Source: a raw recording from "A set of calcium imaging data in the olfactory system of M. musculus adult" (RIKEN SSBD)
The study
In vivo two-photon GCaMP imaging at several levels of the adult mouse olfactory system (sensory neuron cell bodies, their axon terminals in glomeruli, and mitral/tufted cells), comparing activity during nasal airflow and during odors at several dilutions.

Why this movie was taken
It is one recording of that collection, a full field of the olfactory bulb in a living, tracheotomized mouse. GCaMP3 (brighter when calcium rises) reports mitral/tufted cells, inferred to be dendrites in glomeruli. Odor: cinnamaldehyde, 1:1000 (dilution inferred from the file name); artificial sniffing, one cycle per 0.6 s (inferred). Stimulus times are not recorded; onset near 55 s is inferred from other trials of the series, and the end is unknown. Both panels show the same 509 x 509 µm field, 1.99 µm per pixel. Left: fluorescence in gray. Right: dF/F against the mean of 48-53 s; black no change, red +30%, yellow +80%, white +150% or more, blue -25%, cyan -50%. 88 frames, 0.429 s apart, 3-frame running mean, from 39.9 to 77.3 s of 81 s. No motion or bleaching correction; single sniffs are not resolved, and flicker or banding may be aliasing.

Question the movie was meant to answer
Does calcium signal in this field change around the odor period, and if so where, when and in which direction?

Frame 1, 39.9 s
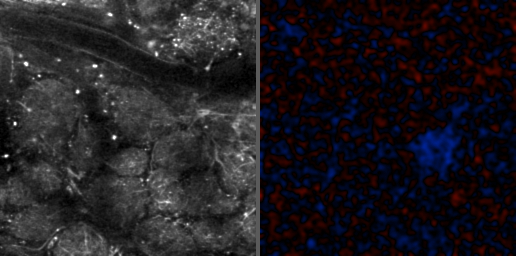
The mitral and tufted cells of this olfactory bulb spread their apical dendrites into glomeruli, the rounded, roughly 60-140 µm territories packed below and above a large blood vessel, which is dark because plasma carries no GCaMP3. From other work, each glomerulus collects axons of sensory neurons expressing one odorant receptor. Their glutamate depolarizes the dendritic tufts, calcium enters, and periglomerular and short-axon cells shape the response through inhibition. Many sensory neurons also respond to airflow, so artificial sniffing can drive glomeruli without odor (PMC13116878). The experiment asks how cinnamaldehyde, expected near 55 s, changes that ongoing activity: excitation should raise the signal, while inhibition or loss of airflow drive could lower it.

At this pre-odor moment, most glomeruli sit close to their 48-53 s level, with only fine, scattered deviations that look like noise. One glomerulus, just beside the small, brighter oval one in the middle of the field, is about 9% dimmer across its roughly 70 µm tuft. Its calcium is therefore lower now than it will be in the reference window, so this is not evidence of odor inhibition. The same tuft is equally dim at the same moment in a repeat trial of this field, which points to a timed change in input, probably linked to the airflow, rather than to a chance spontaneous dip. Resting brightness differs among tufts, but that may reflect expression as much as activity.

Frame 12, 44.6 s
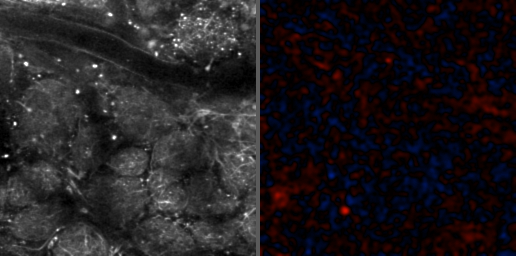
Mitral and tufted cell dendrites are still fluctuating glomerulus by glomerulus before the expected odor, with no sustained response across the field. The tuft that was dim returned close to its reference level within about a second and shows only faint dips afterwards, so its calcium deficit was brief and is better explained by changing input than by lasting suppression.

Other glomeruli rise weakly, by about 5-9%, at different moments. The small oval tuft and the dendrites at the far right brighten near 40.8 s, as they also do in a repeat trial, so this early swing is timed to the trial and probably follows the airflow. A tuft at the lower right edge peaks around 42.5-42.9 s and then fades, and a tuft at the left edge of the lower field fills briefly near 44.2 s. The oval tuft's rise disappears and returns by 43.8 s, which could reflect airflow drive, although undersampled sniffs could produce such a rhythm. One compact spot in the gap among the lower-left glomeruli brightens by 43.8-44.6 s, to about 25%, possibly a small cell body or process. These swings set the background against which an odor effect must be judged.

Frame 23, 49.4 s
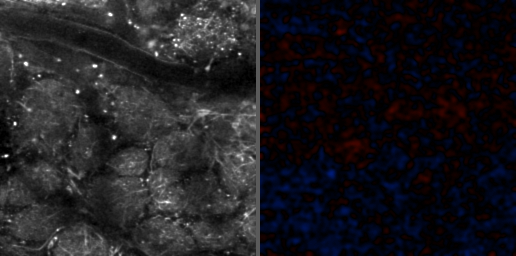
The mitral and tufted dendrites keep fluctuating glomerulus by glomerulus, still ahead of the inferred odor time and without a sustained response. The small oval tuft rises near 45.5 s, weakens, rises again at 46.8 s and fades by 48.5 s. Repeated rises that largely fill one glomerulus fit shared afferent drive, probably airflow-related, although aliasing prevents reading their true rhythm. At 46.3 s, a lower-left tuft and the tuft just below and beside the oval one dip together, then recover within about half a second, so low calcium here need not mean odor inhibition.

The compact lower-left spot stays high through 45.5 s, fades at 46.3 s and is gone at 46.8 s. This roughly 3-s rise without an obvious paired dark edge favors a local calcium transient over tissue movement.

By 49.4 s the lower field is faintly dim while patches above it are slightly bright. That broad, band-like split crosses glomerular borders, so it may be aliasing. Small deviations are also expected inside the reference window.

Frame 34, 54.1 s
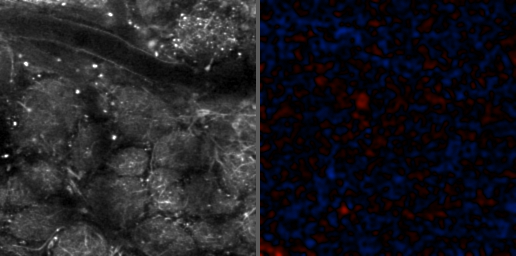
Mitral and tufted dendrites remain near baseline just before the inferred odor time, with no sustained response across the glomeruli. Closeness to baseline is partly built in, because 48-53 s is the reference. The broad split roughly reverses by 50.2 s, then disappears, supporting aliasing over regional excitation or inhibition. Two tufts along the bottom edge dip together by 3-4% at 52.4 s and recover by 53.2 s. The same pair dips at the same time in a repeat trial, so shared, trial-timed input, probably airflow, is likelier than chance. Several tufts, including the oval one and the one that began dim, also carry a weak rhythm of about 1.5 s, the period expected when 0.6 s sniffs are sampled every 0.43 s, with nearly the same phase in the repeat. The upper-middle glomerulus lacks it, so airflow seems to drive some glomeruli and not others.

The clearest changes are much smaller than a glomerulus. Bright processes between the lower-left tufts rise at 51.1-51.9 s, then fall below reference by 54.1 s. The compact gap spot that was active around 45 s fires again, appearing at 52.4 s, peaking near 20% at 53.2 s and fading, so it is probably one small cell or process with recurrent calcium transients. A small patch beside the upper-middle glomerulus rises to about 10% by 54.1 s, and the lower-left corner brightens from 53.2 s; only persistence could link these to odor.

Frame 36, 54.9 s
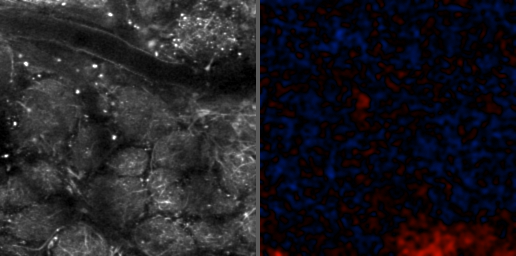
Mitral and tufted dendrites in two neighbouring glomeruli along the bottom edge, right of centre, have begun a shared calcium rise. They are near baseline at 54.5 s and on average about 10% above it at 54.9 s, reaching about 20% in places near the lower edge. The round bottom-edge tuft to their left stays near reference, which fits receptor-specific sensory input opening dendritic calcium entry. The timing fits the inferred odor onset, so this is probably the start of the cinnamaldehyde response, though only persistence can separate it from a large spontaneous event. The rise grows steadily toward the lowest lines, and in a repeat trial these tufts have no such lead over the mid-field ones. Their priority therefore probably reflects lines sampled last in a downward scan, not faster input; the 3-frame mean also blurs true onset.

The compact gap spot fades, completing a brief transient. The lower-left corner and a small patch beside the upper-middle glomerulus stay raised, but both preceded this onset. Most other tufts show no clear response yet.

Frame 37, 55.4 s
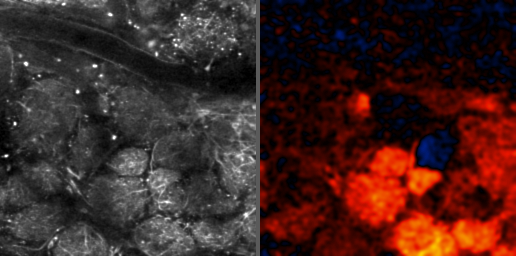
The mitral and tufted dendrites now show a strong, glomerulus-specific response, very probably to cinnamaldehyde; in a repeat trial the same glomeruli respond at nearly the same time. In under half a second, the small oval tuft, the large one below it and the tuft below and beside it rise about 35-45%, and the two bottom-edge tufts reach about 45%. The far-right dendrites rise less, about 20%. Sharp steps at glomerular borders fit receptor-specific sensory drive. The bottom edge's lead is probably only scan timing, since mid-field tufts have caught up within one frame. The weaker haze at lower left could be weak activity or out-of-focus signal.

The tuft touching the oval one on its upper right instead falls by about 5-10%, mostly on its left side. The detector offset is not subtracted, so the true fall may be larger. It is the tuft that was dim at 39.9 s, and the repeat trial shows no dip at onset itself, so this first dip alone could be a fluctuation. Lateral inhibition through short-axon and periglomerular cells, or odor suppression of its own airflow-driven input, could explain it; in other work about a tenth of odor-responsive glomeruli were inhibited (PMC3578271). The large upper-middle glomerulus stays near baseline, although the small patch beside it strengthens, and tissue above the vessel shows no clear response.

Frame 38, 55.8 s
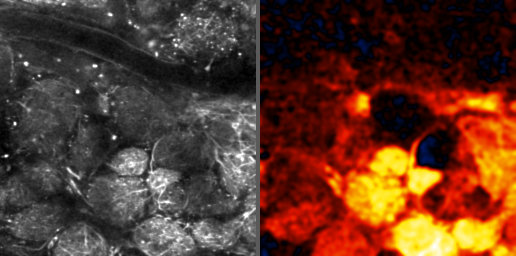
The mitral and tufted dendrites now carry about twice the calcium signal of the previous frame, so the odor-timed excitation is strengthening rather than passing as a brief fluctuation. The oval tuft, the large one below it, the tuft beside these and the bottom-edge pair reach about 75-105%, bright enough to show in raw fluorescence. The climb is nearly linear, which is what a 3-frame mean makes of an abrupt step, so calcium probably entered within about half a second of the odor's arrival rather than building up slowly. The far-right dendrites and a strip below the vessel follow at about 50-70%. The round bottom-edge tuft now joins more clearly, near 30%, suggesting weaker input.

The suppressed tuft is nearly back at baseline: its left side stays about 5% low, while its right side is at baseline. Inhibition may be easing, or out-of-focus light from brightening neighbours may be masking it. A curved process along its left border brightens, probably a dendrite serving an excited glomerulus. The upper-middle glomerulus stays near baseline amid rising surroundings, so the response remains selective.

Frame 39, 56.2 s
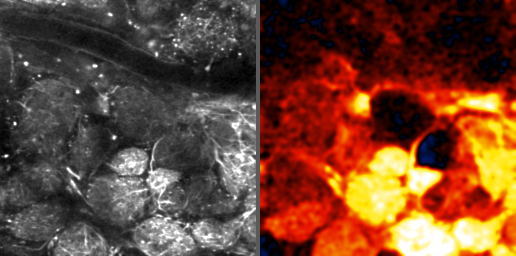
The mitral and tufted dendrites reach the top of their rise. The oval tuft and the larger tuft below it stand near 100-115%, the tuft beside them and the bottom-edge pair near 125-140%, with parts of the pair beyond 150%, the top of the scale. The slower gain is expected once all three averaged frames contain the response, so it says little about adaptation or inhibition yet.

Weaker territories are now recruited: the far-right dendrites approach 80%, while the lower-left and round bottom-edge tufts reach about 35-40%, consistent with lower-affinity receptor input. The strip below the vessel jumps to about 115%, as strong as the main tufts. The small patch beside the upper-middle glomerulus brightens to about 110%, and thin processes become clearer around it and along that glomerulus's upper rim, probably dendrites or small-cell processes.

The upper-middle glomerulus itself remains near baseline behind a sharp border. It may lack drive, or inhibition may be offsetting it. The suppressed tuft's left side stays about 5% low, so its recovery has stalled. Diffuse gains elsewhere may include out-of-focus neuropil signal.

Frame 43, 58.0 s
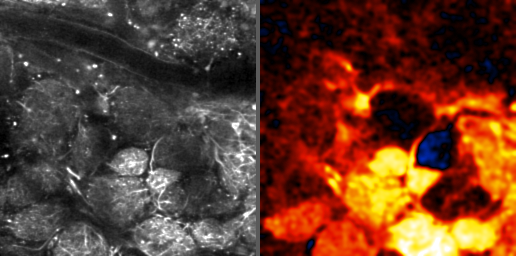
The mitral and tufted dendrites have passed their calcium peak, and their responses are now diverging. The strip below the vessel peaks near 125% at 56.7 s and falls to about 55%; the far-right dendrites and the large tuft below the oval one decline by about a quarter. The oval tuft and the bottom-edge pair hold most of their gain, and the lower-left and round bottom-edge tufts stay near 40%. Such uneven decay probably reflects glomerulus-specific adaptation or inhibition, and a repeat trial shows the same early fall of the strip; since the odor's end is unknown, waning stimulus cannot be excluded.

The suppressed tuft falls further, and by 58.0 s a deficit of about 6-7%, deepest on its left side, fills most of its territory. Its earlier recovery was therefore temporary or masked by neighbours' scattered light, which was greatest just then. In the repeat trial it likewise slips below baseline only as the neighbours pass their peak. Persistence for over two seconds makes odor-linked inhibition, or loss of airflow drive, likelier than a spontaneous dip, and the sharp border argues against bleaching. The tissue just below it drops from about 30% to near 10%, either through delayed inhibition or as that haze recedes.

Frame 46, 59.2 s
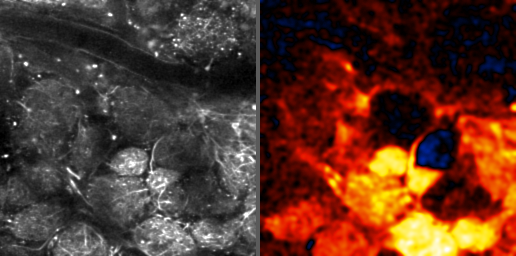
Mitral and tufted dendrites now split more clearly into transient and sustained responders. The strip below the vessel, probably dendrites or neuropil of a separate territory, loses most of its calcium gain within about 0.8 s: it falls from about 55% to 15-20%, then levels off. The oval tuft and bottom-edge pair lose only about a tenth. GCaMP3's slow decay alone is unlikely to hold them this high for over two seconds, so they probably still receive sensory input. Waning odor as the sole cause is therefore less likely than local adaptation or inhibition in the strip, although weaker receptor input could fail first.

The far-right dendrites, the large tuft below the oval one and the patch beside the upper-middle glomerulus decline more gradually. The suppressed tuft stays about 8-9% low on average and 10% or more on its left side, now for over three seconds since its first drop, supporting sustained inhibition or lost airflow drive. The large glomerulus above the vessel stays at baseline, so neither excitation nor inhibition reaches it.

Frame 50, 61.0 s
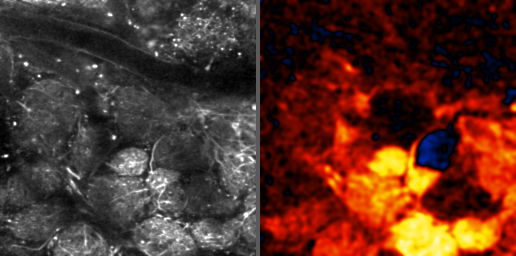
The mitral and tufted dendrites have entered a slow phase of adaptation rather than a shared shutdown. The oval tuft, the tuft beside it and the bottom-edge pair fade only slightly, still near 80-95% about six seconds after onset, which implies that sensory drive, and probably the odor, continues. Weaker responders lose proportionally more: the large tuft below the oval one slips from about 60% to 50%, the lower-left tuft from near 30% to 20%, and the patch beside the upper-middle glomerulus from about 60% to 45%. Weakly activated receptors may adapt sooner, or local inhibition may trim marginal input more effectively.

The suppressed tuft stays about 7-9% low and does not recover as the large tuft fades. Inhibition could still come from the sustained tufts, but lost airflow drive remains possible. A compact bright spot between the upper-middle glomerulus and the oval tuft dims on one flank while its other flank brightens. This pattern fits a sideways tissue shift of about half a micrometre better than calcium loss in a small cell. The strip below the vessel has stopped falling.

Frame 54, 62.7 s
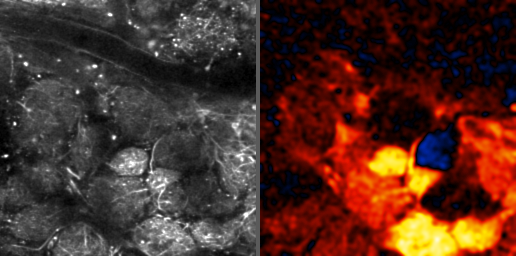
The mitral and tufted dendrites are still sorting into sustained and fading responders about eight seconds after onset. The oval tuft, the tuft beside it and the bottom-edge pair hold near 75-100%, so their sensory drive probably persists. The large tuft below the oval one slips steadily from about 50% to under 40%, and the lower-left and round bottom-edge tufts fall to about 15%. The paired processes left of the large tuft dim with it, possibly because they serve the same circuit. Response size alone does not predict fading, however: the small wedge-shaped territory above the large tuft stays near 45-50%, favouring local adaptation or inhibition over a uniform loss of odor.

The suppressed tuft remains about 9% low, its steadiest deficit so far. A territory left of the paired processes, which had shown only a weak rise of about 15%, has faded back to baseline, with small patches just under it. This is the end of a weak response or of scattered light rather than inhibition, and the glomerulus above the vessel stays at baseline, which argues against general bleaching or focal drift.

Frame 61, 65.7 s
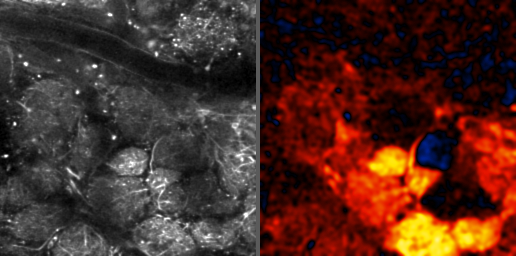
The mitral and tufted dendrites keep roughly half of their peak calcium gain more than ten seconds after onset, so sensory drive probably continues, but adaptation now reaches some stronger responders. The oval tuft and the larger bottom-edge tuft stay near 70-80%, while the tuft beside the oval one and the smaller bottom-edge tuft slip to about 55-65%. The patch beside the upper-middle glomerulus falls from near 45% to 28% by 64.0 s and under 20% by 65.7 s, yet the wedge-shaped territory nearby holds near 40%, again favouring local regulation over a shared odor decline.

The lower-left tuft rises weakly at 63.5-64.0 s, then fades. A larger rise occurs there at the same time in a repeat trial, so this is probably trial-timed input, such as airflow, rather than chance. The territory left of the paired processes stays at or slightly above baseline, so it is not being inhibited.

The suppressed tuft remains low, but its deficit becomes shallower and patchier, from about 9% at 62.7 s to 4% at 64.8 s and 6% at 65.7 s. Inhibition may be easing as excited neighbours adapt, or airflow drive may be returning; the change is still small.

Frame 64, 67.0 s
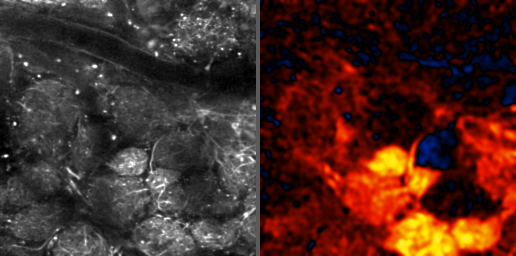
The mitral and tufted dendrites have settled into a near-plateau about twelve seconds after onset, so continued sensory drive probably still balances calcium clearance in the strongest glomeruli. The oval tuft, the tuft beside it and the bottom-edge pair stay near 60-70%. Their small swings since 58 s, about 5% either way, repeat every 1.5 s, the period that undersampled 0.6 s sniffs should give. The rhythm was weaker before the odor and has nearly the same phase in a repeat trial, so each sniff probably carries the odor to these receptors. The large tuft below the oval one has stopped its earlier steady fall and stays near 35%. In other mice, weakening during long odors arose mainly in the sensory neurons (PMC4585128), which could explain the earlier decline. The wedge-shaped territory also persists, while the weak haze around it and over the lower-left tissue thins slightly.

The suppressed tuft remains about 6% low, still shallower than its 9% at 62.7 s, so part of the easing has held. It keeps about two thirds of its own pre-odor sniff rhythm. Airflow drive has therefore not been lost altogether, which makes odor-linked inhibition or partial blockade of that drive likelier.

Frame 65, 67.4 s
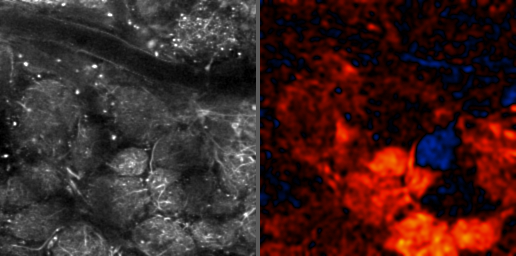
The mitral and tufted dendrites have abruptly left their plateau and are losing calcium together, which probably means that their shared sensory drive has dropped, most simply because the odor ended about twelve seconds after onset. Within one frame, the oval tuft, the tuft beside it and the bottom-edge pair fall from roughly 60-70% to 30-40%. The large tuft below the oval one and the far-right dendrites lose a smaller amount. Earlier fading differed between glomeruli, whereas this synchrony favours a common cause over local adaptation, and a repeat trial also begins to collapse about twelve seconds after its own onset. Clearance then outpaces entry, with GCaMP3 kinetics and the 3-frame mean softening the true drop. Tissue structure looks unchanged, making a focal shift less likely.

The suppressed tuft does not rebound; its deficit deepens from about 6% to 9% and becomes more uniform, mainly because its right side falls. The territory below it loses its last few percent of gain. Inhibition may outlast excitation, but reduced scattered light from dimming neighbours could also expose the deficit. Its recovery, or lack of it, should now help separate odor-linked inhibition from lost airflow drive.

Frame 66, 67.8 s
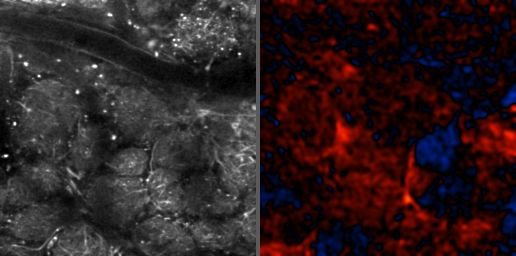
The mitral and tufted dendrites have lost most of their remaining odor-evoked calcium, so the collapse continues rather than being a brief dip. The oval tuft, the tuft beside it and the bottom-edge pair fall from about 30-40% to 5-10%. This strongly supports an abrupt loss of sensory drive, probably odor offset, perhaps sharpened by local inhibition.

Clearance is uneven. The wedge-shaped territory falls only slightly, to about 30%, and parts of the far-right dendrites stay about 20% up. The curved process and its bright lower branch point now stand out, the branch point near 30-50%; thicker processes may clear calcium more slowly, or their cell may still be active.

The round bottom-edge tuft slips patchily below reference, as does the territory below the suppressed tuft, by only 1-2%, suggesting lingering inhibition, weaker baseline drive or lost scattered light. The suppressed tuft stays about 8% low. Its right side, which had been near baseline while the neighbours were brightest, is now as low as its left, so scattered light from those neighbours was probably masking part of the deficit.

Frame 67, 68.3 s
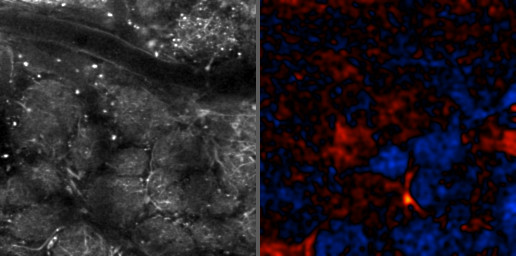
The mitral and tufted dendrites that cinnamaldehyde excited most have now overshot their baseline, with the oval tuft falling from a weak rise to about 11% below reference. The tuft beside it and the larger bottom-edge tuft go 6-7% under, more patchily, while the smaller bottom-edge tuft sits near baseline. Slow calcium clearance alone should return a tuft to baseline, not below it. These tufts therefore probably held some airflow-driven calcium before the odor, which adapted sensory neurons or lingering local inhibition now remove. The same tufts undershoot after the collapse in a repeat trial. Sharp borders and unchanged tissue structure argue against focal drift.

The shutdown is still selective: the wedge-shaped territory and parts of the far-right dendrites remain about 20% up. The curved process's branch point rises to about 60% at its brightest as its neighbours dim, and it also rises after the collapse in the repeat trial, so its calcium is probably still entering, which weakens the slow-clearance explanation. The suppressed tuft stays about 9% low without rebounding, and the round bottom-edge tuft's deficit becomes more uniform.

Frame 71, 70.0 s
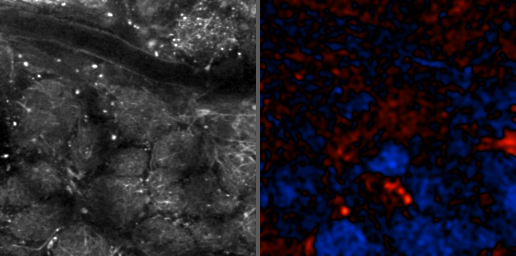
The tuft that was suppressed during the odor now regains its calcium, climbing from about 9% below reference at 68.3 s to baseline by 69.6-70.0 s. Recovery within about two to three seconds of the others' collapse, seen also in a repeat trial, supports odor-linked suppression, either lateral inhibition from excited glomeruli or odor blocking its own receptor drive. In other work, odor-inhibited bulb neurons likewise resumed firing quickly after odor (PMC3578271). A general airflow loss fits less well, because the oval tuft stays about 13% low at the same time. The round bottom-edge tuft and the larger bottom-edge tuft also stay about 10% low, and the lower-left tissue slips a few percent under reference, so an after-suppression is spreading or being unmasked, probably through adapted sensory neurons or lingering inhibition.

Excitation now survives only locally. The wedge-shaped territory fades to about 5%, while parts of the far-right dendrites hold about 20%. The curved process loses its upper arm first and its branch point last, yet beaded dendrites in the neighbouring large tuft stay about 30-45% up at their brightest, and the compact spot in the gap, active before the odor, climbs to about 40%. The repeat trial shows the same late activity in the same places, so these cells are probably responding to odor offset, as some juxtaglomerular neurons do (PMC3578271).

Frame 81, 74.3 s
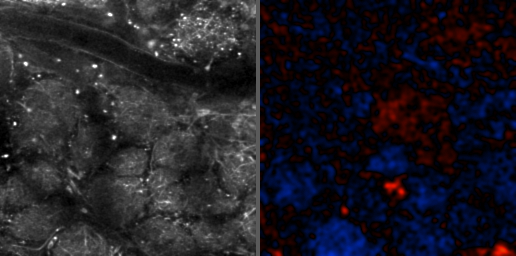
The mitral and tufted dendrites are slowly re-equilibrating after the odor. The oval tuft recovers from about 13% to 7% below reference, while the round bottom-edge tuft reaches about 14% low at 72.1 s and then eases to about 10%. Such staggered recovery fits sensory adaptation or lingering inhibition being relieved separately in each glomerulus.

Residual excitation also fades: the wedge-shaped territory reaches baseline by about 71.3 s, and the far-right dendrites follow by 74.3 s. The beaded dendrites lose only their lowest bead and hold about 30%, and the gap spot stays near 40% until 73.4 s before falling to about 20%. Dendrites at the lower-right corner rise from about 70-71 s. A repeat trial shows nearly the same time courses, including the gap spot's seconds-long response and the lower-right rise. These few cells are therefore probably driven by the odor's end through the local circuit, not firing at random.

The upper-middle glomerulus, unresponsive to the odor, gains about 5% by 74.3 s, and the formerly suppressed tuft is patchily 3-4% above reference. Release from inhibition is possible, but so are airflow-linked fluctuations.

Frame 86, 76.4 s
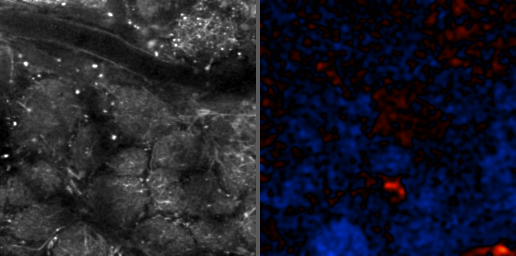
The mitral and tufted dendrites remain mostly in a low-calcium state about nine seconds after the collapse, with no rebound. The round bottom-edge tuft is still roughly 12% low inside a sharp border, fitting glomerulus-specific adaptation or lingering inhibition, while the oval tuft stays about 7% low. The far-right dendrites, near baseline at 74.3 s, slip about 6-7% below it. Faint deficits now cross many borders in the lower field. Bleaching or focal drift explains them poorly, because the glomerulus above the vessel keeps its baseline signal and the tissue lies within about 0.2 µm of its earlier position; weaker airflow-driven input shared by many glomeruli, or sniff aliasing, is likelier.

The upper-middle glomerulus loses part of its gain, and the formerly suppressed tuft rises weakly at 75.6 s, then returns near baseline by 76.4 s. It swings up and down at these times in a repeat trial too. These brief swings favour resumed airflow-linked input over a sustained release from inhibition.

The beaded dendrites and lower-right dendrites stay bright, so their cells probably remain active independently of the surrounding tufts. The gap spot has ended its response, reaching baseline by about 75 s.

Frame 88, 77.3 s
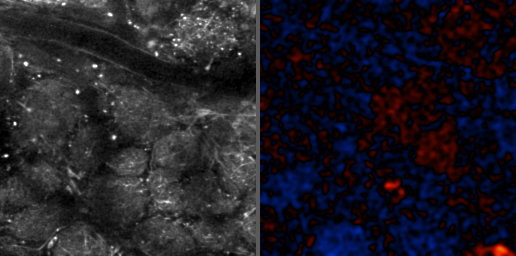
The formerly suppressed tuft gains calcium again, going from near baseline at 76.4 s to about 6% above reference across its territory by 77.3 s. The same rise, about 8%, ends a repeat trial at the same moment, so a trial-timed, airflow-linked input is likelier than either a chance spontaneous event or a lasting rebound from inhibition. The sniff-period rhythm of about 1.5 s is also back at its pre-odor size in this tuft and keeps its earlier phase, so artificial sniffing evidently continued through the odor and after it. The upper-middle glomerulus also stays weakly raised.

The oval tuft nears baseline, and the round bottom-edge tuft's deficit becomes shallower and patchier. The faint dimming across the lower field eases with them, as airflow or aliasing could produce. The beaded dendrites shrink slightly but stay active, as do those at the lower right.

Overall, the recording shows selective excitation from about 55 s, one suppressed tuft, uneven adaptation, and a synchronous collapse from 67.4 s, probably odor offset. Glomerulus-specific after-suppression followed. Continued sniffing makes a general loss of airflow an unlikely cause, but adaptation and lingering inhibition cannot be separated here.

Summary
Mitral and tufted cells receive sensory-neuron glutamate in the tufts they spread inside glomeruli; calcium entry there brightens GCaMP3, and local interneurons shape the response. From 39.9 to 54.1 s the tufts showed only small, brief fluctuations, some filling one glomerulus. Many of these recur at the same times in a repeat trial, so they probably follow the airflow. From 54.9 s a bottom-edge pair rose, joined by 55.4 s by the oval tuft, its neighbours and the far-right dendrites; the pair's lead is probably scan timing. The strongest reached about 100-140% near 56 s, with parts above 150%. One tuft beside the oval one fell by about 5-10% and stayed low apart from a near-recovery around 56 s, while the upper-middle glomerulus stayed near baseline. Responses then diverged: the strongest tufts still kept roughly half their gain after twelve seconds, while a strip below the vessel lost most of its gain within about two seconds, probably through local adaptation or inhibition. At 67.4-68.3 s most excited tufts collapsed together, probably at odor offset, and several fell 5-15% below baseline. The suppressed tuft recovered by about 70 s. By 77.3 s it was slightly raised, most deficits were easing, and a few dendrites remained active.

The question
Yes: calcium signal changes around the inferred odor period, in both directions. It rises from 54.9 s in many glomeruli of the lower and right field, peaks near 56 s, and mostly collapses between 67.0 and 68.3 s. It falls in one glomerulus from 55.4 s until about 69.6 s, clearly from 58 s, and in the oval and several bottom-edge or lower-left tufts after the collapse. Tissue above the vessel changes little. The frames at 55.4, 61.0, 67.8 and 68.3 s show this best. A repeat trial of the same field (recording 5) shows the same excited and suppressed glomeruli, about twelve seconds of response, the same collapse and undershoot. The movie answers where, when and which direction clearly, but attribution to cinnamaldehyde only partly: stimulus times are inferred, and neither trial includes an odor-free control.

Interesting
1. The suppressed tuft was also dim at 39.9 s and raised at 77.3 s, in both trials, so its input varies with the trial's timing and probably with airflow. It carries the 1.5 s rhythm expected from undersampled sniffs, and keeps about two thirds of it during the odor. Cinnamaldehyde may therefore partly block its airflow-driven receptors, or excited neighbours may inhibit it, although strong lateral inhibition was scarce in other work (PMC6367436). Suppression is fairly certain, its mechanism is not. Imaging its sensory terminals, with airflow on and off and local GABA receptor block, would separate these.

2. The oval and bottom-edge tufts undershot baseline after 68.3 s and recovered at different rates. Adapted sensory neurons or lingering inhibition could leave airflow drive weakened. I am fairly sure the undershoot is real, since it respects glomerular borders and recurs in the repeat trial. Varying odor duration, with airflow stopped and with terminal imaging, would test its cause.

3. The curved process's branch point rose as tufts collapsed, a compact gap spot responded from about 68 to 75 s, and beaded dendrites stayed bright to 77.3 s. All three recur in the repeat trial, so they are probably offset responses of particular cells rather than random firing; some juxtaglomerular neurons respond to odor offset in other work (PMC3578271). Confidence that they are trial-locked is high, but the cell types are unknown. Sparse labelling with faster, volumetric imaging would identify them.

